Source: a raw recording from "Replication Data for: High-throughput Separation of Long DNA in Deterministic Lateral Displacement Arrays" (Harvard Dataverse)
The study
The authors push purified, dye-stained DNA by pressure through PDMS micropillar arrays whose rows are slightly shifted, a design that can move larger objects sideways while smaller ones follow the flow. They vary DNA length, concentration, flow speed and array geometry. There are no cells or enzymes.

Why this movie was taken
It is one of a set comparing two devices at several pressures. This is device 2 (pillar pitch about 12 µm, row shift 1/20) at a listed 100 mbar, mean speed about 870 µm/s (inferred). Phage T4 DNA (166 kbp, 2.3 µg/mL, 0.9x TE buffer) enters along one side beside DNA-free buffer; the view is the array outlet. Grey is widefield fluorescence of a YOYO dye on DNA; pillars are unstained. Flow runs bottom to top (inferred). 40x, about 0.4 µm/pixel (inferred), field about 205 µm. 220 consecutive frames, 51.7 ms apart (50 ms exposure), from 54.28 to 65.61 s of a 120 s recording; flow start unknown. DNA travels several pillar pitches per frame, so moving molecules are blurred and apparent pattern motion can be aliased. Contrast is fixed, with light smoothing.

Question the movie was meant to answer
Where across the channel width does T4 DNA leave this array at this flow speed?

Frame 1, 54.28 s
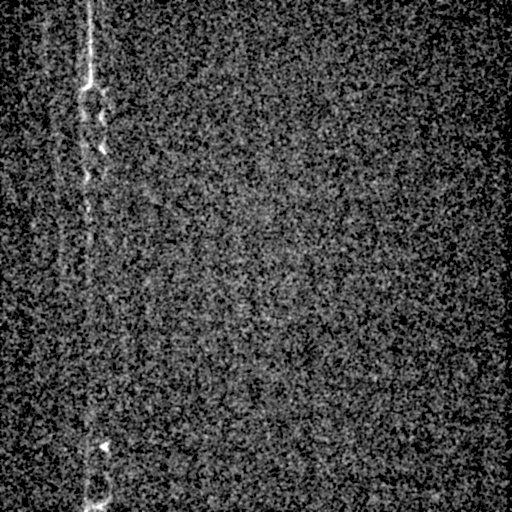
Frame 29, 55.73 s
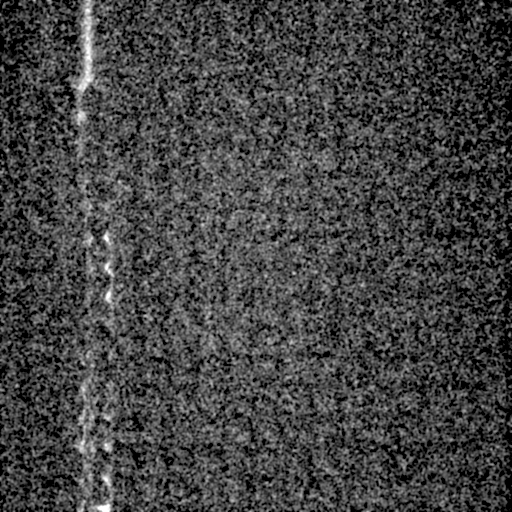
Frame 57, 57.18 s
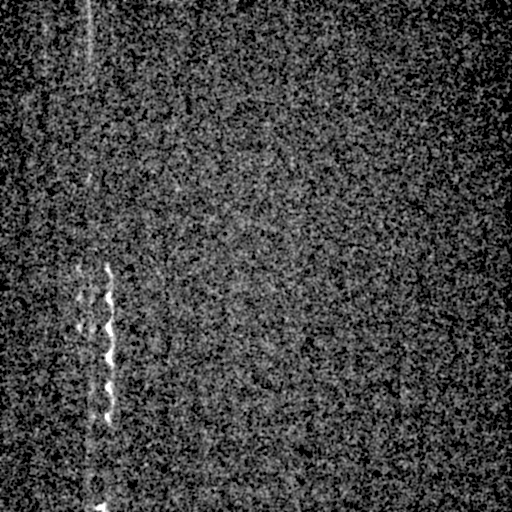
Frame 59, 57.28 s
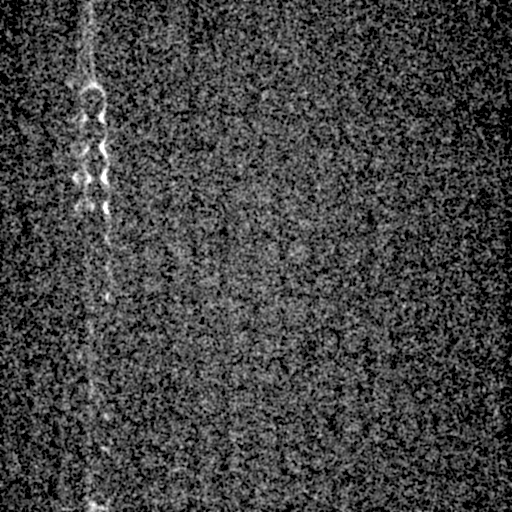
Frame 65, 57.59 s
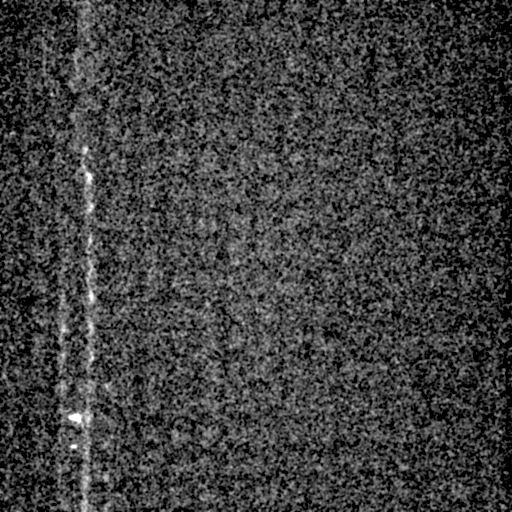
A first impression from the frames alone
Head-on pillar contacts are confined to a short stretch of the array, and DNA accelerates once past it. Cups, rings and bridges appear in the most upstream rows (54.59, 54.90, 58.16, 60.75, 61.06, 62.04, 62.56, 63.33 and 65.14 s), and are nearly absent in the middle of the visible array although the same molecules pass those pillars. Creeping signals there move at about 0.24 mm/s, then reach 0.5-0.9 mm/s downstream. Two guesses fit. In a 1/20 array a narrow lane meets pillar centres only at particular rows of each 20-row cycle, so this may be one such splitting zone. Or contact may stop where the column tilt ends before the outlet splay. Either would link contact to the displacement mechanism. A few defective or sticky pillars would be the ordinary cause, but contacts occur on two columns and more than one row.

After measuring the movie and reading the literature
DNA snags on pillars only where rows shift
In two fast-flow recordings of one device, long DNA repeatedly draped across pillars in the last three visible shifted gaps of a sorting array and moved more slowly on average there, but almost never did so in the ten straight gaps that follow; the cause was not tested directly.

What cannot be tested comes first. The view begins inside the contact zone, so a "short stretch" is unproven; there is no flow field and no second device 2. Direct speeds do not confirm the acceleration: at 100 mbar the shifted-row value is aliased, and at 200 mbar the fitted peak is faster, not slower, in the shifted rows.

What is seen is a clear downstream edge. I located the pillars and counted frames in which DNA fills the space between two successive pillars of a column. At 100 and 200 mbar, 11 of 12 shifted gaps have at least five such frames against 0 of 40 gaps downstream (397 v 13 frames). Lane DNA is present beside the downstream pillars too, except on one column at 200 mbar where it is sparse. The result does not depend on threshold.

The edge is geometric. Columns shift about 1 px per row upstream of the row at y=402 and hardly at all after it; the difference is close to the designed 1/20. The sorting array thus ends inside the field. This supports the reader's second guess over a splitting zone as the reason contact ends. It is one boundary in one field. That shifted rows make flow split on each pillar and push DNA onto it is inference.

DNA is also denser along the stream in the shifted rows: 1.57 times at 100 mbar and 2.00 times at 200 mbar, with a step at the same row, against 1.11 and 1.07 (not different from 1) at 10 and 1.7 mbar. In steady flow this means lower mean speed. The reader's 0.24 mm/s equals one pillar pitch per frame and should not be trusted.

Several measurements limit the reading. Shift alone is not enough: at 10 mbar 0 of 15 shifted gaps qualify, and shifted device 1 shows little bridging. At 1.7 mbar the few contacts are in straight rows, probably slow or stuck DNA. On one column contact already declines before the boundary, and at 200 mbar signal is lost from that column's right side going downstream, as a stream sliding past would give. So a favourable stream position may explain why contact is so frequent here. Pressure, stream width and stream position are confounded.

The paper describes DNA stretched across flow and spanning pillars, but plots only outlet profiles for device 2. I found no report of contact ending at a shifted-to-straight boundary. The edge itself is expected from the device geometry; what remains of interest is the difference between slow and fast recordings, seen in one device.

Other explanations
1. Splitting zone, the stream meeting pillar centres only at some rows of the 20-row cycle. As the reason contact ENDS: about 10%, since contact and density step at the tilt end. As a reason it is FREQUENT here: about 50%. For it: the column 3 decline above, and at 200 mbar the signal to the right of column 3 falls from 32 to 5 going downstream, as in a stream crossing that column. Needs a view 20-40 rows upstream.
2. Sticky or defective pillars: about 3%. Six gaps on two columns, mean contacts 1.6-2.1 frames at 100 mbar, none at 10 mbar on column 3 at those gaps.
3. Detection or illumination: about 2% for the contact map (dimmer lower rows work against detection; lane DNA seen in straight rows). Part of the density ratio is illumination correction, but 1.28 and 1.60 remain without it.
4. Bleaching or focus: about 3%. Density ratio is near 1 at 10 and 1.7 mbar, where exposure is longer.
5. Literal creep at 0.24 mm/s: not supported; one pitch per frame.

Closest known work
Nearest: PMC9611613 (opened, the source). Same: long T4 DNA stretched across flow and spanning pillars. Left as new: the count by row and its stop at the shifted-to-straight boundary.
PMC12177873 (opened, passages): numerical theory for rigid particles; slanting a lattice changes migration velocity and direction. Differs: no polymer draping, no boundary.
PMC10893274 (opened, passages): lambda DNA at 400 µg/mL; stagnation zones and vortices between pillars of a quadratic array. Differs: elastic waves, and DNA accumulating in an unshifted array, at far higher concentration.
PMC10603618 (opened, passages): vortex pairs and waves with shaped pillars. No tilt boundary.
PMC11506467 (search opening only): DLD boundary correction for cells.

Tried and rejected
Speed by frame correlation: usable at 1.7 and 10 mbar (10 mbar 0.21 v 0.19 mm/s, no change across the boundary); aliased at 100 mbar; at 200 mbar it goes against a slow-down.
Variance-ratio contact map: columns 2-3 misplaced by DNA; replaced by centres fitted to dark discs.
Neck signal: mainly the density step, but at 200 mbar also shows loss to the right of column 3 going downstream; an earlier draft understated this.
Device 1 bridging ratio: low (0.19-0.27) mid-field, 0.33-0.44 near the top by bright debris; coarse, not decisive.
Processing: the contact map is counted frame by frame, so averaging did not create it; pillar centres come from time-projected images. 50 ms exposure blurs shapes, so cups and rings may merge positions within a frame. Gamma was inverted and intensities clip at 0 in about 10% of pixels, so density ratios are approximate. The excerpt is 11 s of 120 s; steadiness outside it is assumed.

